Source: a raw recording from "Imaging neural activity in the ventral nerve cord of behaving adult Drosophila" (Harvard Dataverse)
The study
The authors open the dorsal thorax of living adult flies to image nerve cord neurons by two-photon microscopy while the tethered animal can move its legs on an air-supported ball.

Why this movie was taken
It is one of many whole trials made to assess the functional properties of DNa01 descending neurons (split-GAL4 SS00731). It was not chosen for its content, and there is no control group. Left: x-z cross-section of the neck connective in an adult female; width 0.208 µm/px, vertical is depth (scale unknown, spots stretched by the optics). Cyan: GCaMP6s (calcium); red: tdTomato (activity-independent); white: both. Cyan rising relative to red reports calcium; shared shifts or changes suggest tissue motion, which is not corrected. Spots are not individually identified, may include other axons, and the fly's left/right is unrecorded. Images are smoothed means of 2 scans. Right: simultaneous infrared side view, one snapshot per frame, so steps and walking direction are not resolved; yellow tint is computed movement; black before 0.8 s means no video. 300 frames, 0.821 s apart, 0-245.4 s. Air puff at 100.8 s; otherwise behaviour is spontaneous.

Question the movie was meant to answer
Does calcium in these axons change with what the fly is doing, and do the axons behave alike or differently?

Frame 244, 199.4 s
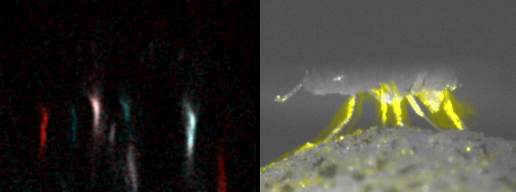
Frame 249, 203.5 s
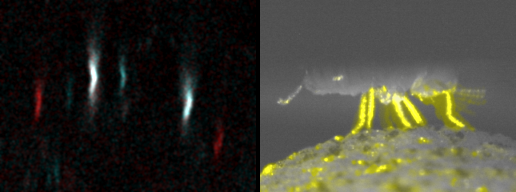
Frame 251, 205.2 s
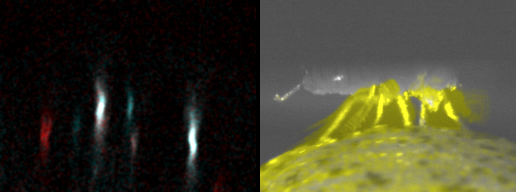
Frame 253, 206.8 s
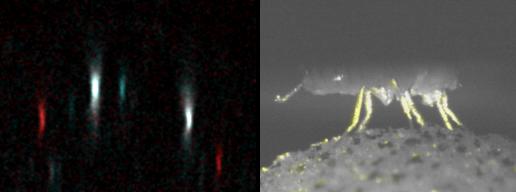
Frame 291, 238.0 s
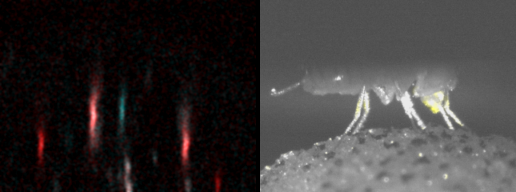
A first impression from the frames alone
One axon of the probable pair keeps raised calcium for many seconds after walking stops, while its partner clears quickly. Seen: legs and ball are almost still from 206.8 s. The partner is tdTomato-tinged by 210.1 s and clearly dominated by tdTomato at 224.1 s. The first axon is still GCaMP6s-rich or balanced at 210.1 s, still pale at 216.7 and 224.1 s, and at rest only by about 233-238 s. The same axon cleared much faster after the halt at 74.7 s, so slow indicator clearance is an unlikely cause. Inference: weak drive continued on one side while the fly stood, perhaps a retained turning bias, postural tone or motor readiness. A descending neuron known mainly for steering during walking would then also carry a one-sided signal without locomotion.

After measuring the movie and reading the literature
One steering axon stays active after walking stops
At one of nine longer stops measured in two flies, calcium in one of two matching brain-to-nerve-cord axons faded over about 25-30 seconds while its partner cleared in a few seconds, although the same axon cleared quickly at other stops.

What could not be tested comes first: whether the axon was spiking, which way the fly last turned, and whether the axon is certainly DNa01. The long tail was seen in 1 of 9 halts of at least 5 s, in one of two flies.

DNa01 is a left-right pair of descending neurons whose imbalance goes with turning. After walking stopped at 206.9 s and the fly stood to the end of the recording, calcium in one axon lost half its signal in 9.9 s, the partner in 1.6 s; at 10 s they held 0.40 and 0.11 of their range. The first axon settled near 236 s. Its decay constant is 18 s with a free floor and 12 s with a fixed one; the other 17 axon-halts gave 1.1-5.1 s with the fixed floor.

Processing is an unlikely cause. Frames are smoothed means of two scans, which blurs about a second, not 25, and equally for both axons. Fixed contrast clips bright pixels, but removing them and using tdTomato-only masks changes nothing. The excerpt ends at 245.4 s, after the plateau. GCaMP and tdTomato profiles coincide in the tail, though a neurite hidden within the spot remains possible.

The tail is not a fixed trait of the axon: it cleared quickly at 75.5 s, at 106.7 s and in a 55 s halt in the next trial. Nor is it higher prior activity: over the preceding 10 s this axon was the less active one (0.58 versus 0.87), although at the halt itself it stood slightly higher (0.82 versus 0.65). In the next trial the same axon rose alone for about 20 s while the ball was still, GCaMP 2.5-fold and tdTomato 1.2-fold, partner flat, until a brief movement. In the other fly one axon held a low plateau for about 5 s after a brief movement, and one halt showed a moderate lag.

I commit to a slowly waning one-sided drive for this event (about 70%); a temporary change in calcium handling is the main rival. Turn bias, tone or readiness are suggestions only. Leg posture did not measurably change, and ball drift was inconsistent between measurements and unrelated to imbalance.

The source text read does not report it; its figures were unavailable. The nearest paper opened, PMC12279373, shows lateralised odour responses in the related DNa02 during immobility. What is left as new is a spontaneous, tens-of-seconds version in a probable DNa01 axon, in one fly. Every halt in the archive should be tested against ball tracking before more is claimed.

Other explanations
1. Temporary slow calcium clearance or release in that axon without electrical drive: about 20%. For: smooth monotonic fall; only electrophysiology can exclude it. Against: fast clearing at other halts, and less, not more, prior activity.
2. Higher calcium load: about 2%. For: 0.82 versus 0.65 at the halt. Against: prior 10 s load reversed; equal or higher loads cleared fast.
3. Motion, focus, saturation, display scaling: about 2%. Against: a check controls.
4. Overlapping neurite: about 6%. Against: profiles match best when the tail is largest. For: at low calcium small GCaMP/tdTomato mismatches appear in both axons; a neurite wholly inside the spot cannot be excluded.
5. Unseen posture or ball torque accompanying the drive (a version of the best explanation). Legs within about 0.7 px. Ball texture drifted by several px in the tail in one measurement but only 0.55 px in 10 s from another start frame. No relation to imbalance over 10 fly 2 halts (rho 0.07, p 0.85) or 9 fly 1 halts (rho -0.43, p 0.24); noisy, so no conclusion.

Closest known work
Nearest: PMC12279373 (opened, passages). DNa02, a related steering type, hyperpolarises at stops, yet responds to lateralised odour during immobility ('latent steering drives'), and rises about 250 ms before movement; DNa01 steering filters are more sustained and its right-left difference follows rotation. Same: lateralised steering-cell activity without walking. Left as new: a spontaneous, slowly waning one-sided calcium signal lasting tens of seconds in a probable DNa01 axon. Against generality: in its example recording DNa01 also hyperpolarises at a stop, like 17 of 18 axon-halts here.
PMC12778575 (opened, passages): DNa01 pair imaging; right-left difference follows rotation; rest compared as summed activity. No one-sided tail in passages read.
PMC9605690 (opened, passages): few DNs encode resting; cautions that GCaMP6s decays slowly after behaviour.
PMC10881393 (opened, passages): steering signal; standing mostly excluded.
PMC6197219: source.

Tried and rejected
Needed but not possible: electrical recording; turn direction before the halt (snapshots do not resolve it); cell identity; further flies.
Run and rejected as cause: saturation, masks; neurite overlap by profile; prior load; repeated frames; small movement at the right-hand body end (r 0.10, similar in the quiet 78-100 s halt); ball drift (inconclusive).
Against my reading: 17 of 18 axon-halts lack the tail; tau depends on the assumed floor; in short halts (2.4-5 s) several axons had not reached half by the end, so tails cannot be ruled out there. My earlier statement that weaker one-sided signals occur in 3 of 3 movies was too broad: the 1427 case (157.9 s) is a faster fall from a lower start in the partner (0.26 versus 0.64).
Searches finding no report of this tail: checks.

